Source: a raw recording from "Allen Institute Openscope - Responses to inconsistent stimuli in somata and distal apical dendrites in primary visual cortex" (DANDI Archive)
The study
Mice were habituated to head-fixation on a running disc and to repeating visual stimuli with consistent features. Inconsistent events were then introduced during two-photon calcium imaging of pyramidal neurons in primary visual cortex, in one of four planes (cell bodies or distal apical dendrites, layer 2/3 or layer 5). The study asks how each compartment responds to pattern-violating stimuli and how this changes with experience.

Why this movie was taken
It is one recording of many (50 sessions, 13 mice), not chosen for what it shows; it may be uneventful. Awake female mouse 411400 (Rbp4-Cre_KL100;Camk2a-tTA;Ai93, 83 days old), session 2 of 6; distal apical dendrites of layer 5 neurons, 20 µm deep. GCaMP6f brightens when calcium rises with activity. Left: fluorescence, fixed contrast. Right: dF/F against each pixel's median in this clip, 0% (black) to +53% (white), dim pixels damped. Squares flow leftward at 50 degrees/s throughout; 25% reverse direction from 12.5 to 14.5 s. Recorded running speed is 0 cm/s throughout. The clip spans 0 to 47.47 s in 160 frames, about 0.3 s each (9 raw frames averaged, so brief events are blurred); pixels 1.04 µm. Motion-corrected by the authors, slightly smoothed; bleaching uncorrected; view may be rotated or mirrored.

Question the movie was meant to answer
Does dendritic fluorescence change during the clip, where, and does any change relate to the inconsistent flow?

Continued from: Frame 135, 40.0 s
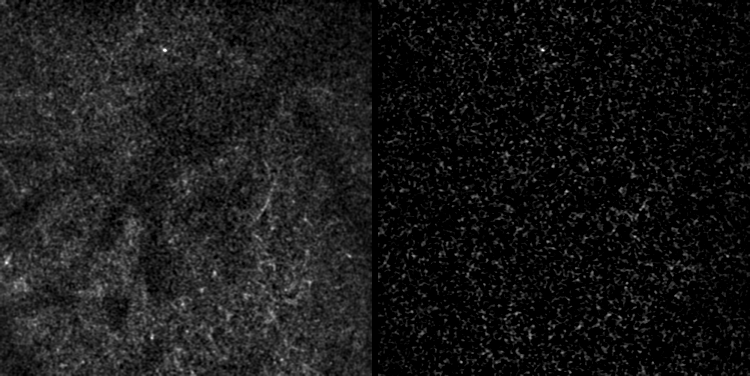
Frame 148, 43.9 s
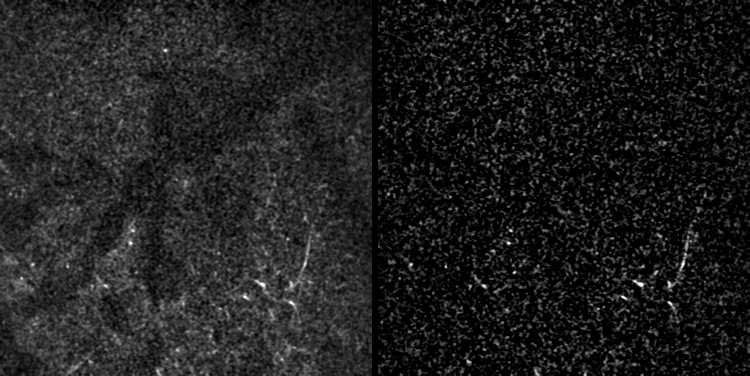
Several layer 5 tuft branches become active together twice in quick succession, at 43.0 and 43.9 s. At 42.7 s a segment roughly 20 µm long and a bright spot with a thin process begin to rise; by 43.0 s the segment has become a bright curved dendrite, a second stretch in line with it has joined, and the process below the spot is bright along about 40 µm. These are the branches that were active together at 4.2 to 4.5 s and at 19.7 s, so one tuft, or a fixed group of neighbours, has now been recruited three times. Little remains by 43.3 s.

At 43.9 s a different set lights up: a curved dendrite roughly 70 µm long, three or four short segments near its lower end and some distant puncta. A dendritic calcium spike or back-propagating burst in another tuft could do this, but no continuous tree is visible and coactive neighbours remain possible. The mesh elsewhere shows no clear change.

The thin dendrite of 40.0 s strengthened at 40.3 and 40.6 s, which favours weak activity there. The persistent punctum stays bright in fluorescence while its dF/F fluctuates, which favours a compact structure near focus over sustained calcium entry. Nearly 30 s after the reversal, all this is probably spontaneous.

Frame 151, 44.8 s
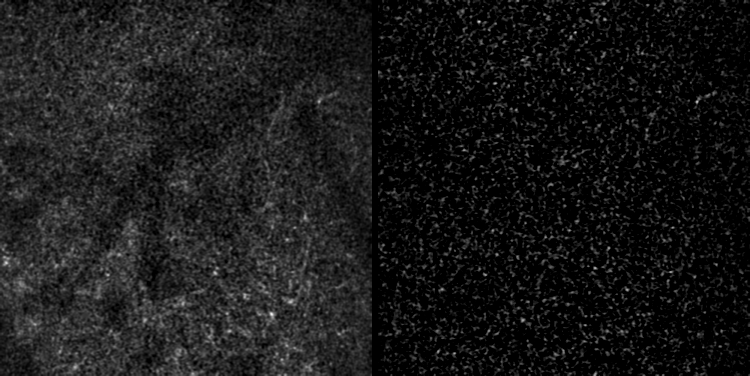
The layer 5 branches active at 43.9 s return to rest within about 0.6 s, so this was another brief event. At 44.2 s the curved dendrite keeps only a faint lower stretch in dF/F and its neighbouring segments shrink to weak puncta, while the distant puncta are already lost; by 44.5 s no branch stands out. This stepwise fall fits calcium clearance and GCaMP6f decay after a shared dendritic spike or back-propagating burst. The curved dendrite can still be faintly traced in fluorescence at 44.8 s with no dF/F, so it probably stayed near the plane, which makes real calcium entry there more convincing than at 43.9 s alone. The distant puncta remain uncertain.

The persistent punctum stays bright through 44.5 s and drops out within one frame at 44.8 s, so a compact structure leaving focus is likelier than calcium falling, though the mesh shows no clear change. A segment roughly 25 µm long appears far from it in that frame with modest dF/F; weak activity or refocusing could explain it. Thirty seconds after the reversal, nothing suggests a delayed response.

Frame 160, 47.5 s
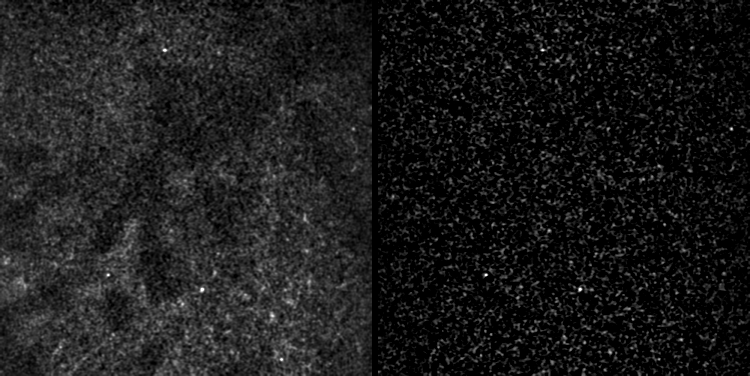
The layer 5 tufts end the clip quiet at branch scale, with calcium signals confined to isolated puncta. The segment seen at 44.8 s is gone by 45.4 s, and no branch follows it. Two puncta near one edge brighten at 46.6 s and are lost by 47.2 s. Three others, some more than 200 µm apart, then stand out at both 47.2 and 47.5 s, and a fourth joins at 47.5 s. All four were raised earlier in the clip. Two successive frames argue against photon noise, and local synaptic calcium entry into spines or varicosities is possible. At least one was already visible at rest from 45.4 s, however, so compact structures coming into better focus fit equally well.

Across the clip, the tufts show brief spontaneous-looking events, strong branch activity usually fading within about 0.6 s, both before the reversal and long after it, and one set of branches is recruited three times. None marks the reversal clearly, but a single reversal in one plane cannot exclude a weak or sparse response.

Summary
Layer 5 pyramidal neurons extend apical tufts into layer 1, where, in other work, feedback inputs and dendrite-targeting inhibition shape local spikes. Calcium entering during these spikes, or during somatic spikes travelling up the trunk, brightens GCaMP6f.

Here the tufts were mostly quiet, broken by brief, selective events. Segments flashed from 0.6 s, and a group of branches was active at 4.2 to 4.5 s. One small site was active from 6.3 to 7.8 s and repeatedly later. The widest event came at 9.9 s and ended by 10.4 s, before the reversal. During the reversal (12.5 to 14.5 s) one segment flashed at 12.5 s, small sites at 12.8 s, and a few puncta stayed raised; another segment followed at 14.9 s. Branches lit again at 19.7 s, a single long dendrite at 24.8 s, and groups at 34.6, 36.1, 36.7, 37.6, 43.0 and 43.9 s. Shared onset and graded fading fit single-tuft spikes or bursts, but coactive neighbours remain possible. Field-wide flicker was diffuse background, nearly equal in vessel shadows and tissue.

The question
The movie answers this partly. Dendritic fluorescence clearly changes, in short branches and compact sites rather than across the field; 9.9, 19.7, 24.8, 37.6, 43.0 and 43.9 s show it best, each fading within about 0.6 s. A link to the inconsistent flow is not shown. The segment at 12.5 s was already faintly raised at 12.2 s, before the reversal. Those at 12.8 and 14.9 s lasted one frame, like flashes during uniform flow. Active area during the reversal was ordinary, near the middle of equally long windows across the clip. The widest events came about 2.6 s before the reversal, or more than 5 s after it ended. One reversal and averaged frames cannot exclude a sparse or weak response.

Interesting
First, the same curved dendrite and bright spot, about 75 µm apart, were active together at 4.2 to 4.5, 19.7 and 42.7 to 43.0 s. This recurrence (high confidence) suggests one tuft, or a fixed coactive group (low confidence on which). Volumetric imaging with a sparse structural label would tell.

Second, one compact site was active at 4.8, 6.3 to 7.8, 9.0 to 9.9, 12.5, 22.7, 30.2 to 31.6 and 41.2 s, mostly without its neighbours. It could be a strongly driven segment or a vertical process; confidence is high for recurrence, low for cause. Glutamate imaging at the site would test for synaptic drive.

Third, two puncta over 150 µm apart rose and fell together (correlation about 0.7), and weakly followed the contrast of the resting mesh. Small axial movement is likelier than shared input (moderate confidence), so isolated puncta here are poor evidence of activity. A calcium-insensitive red label would separate these.

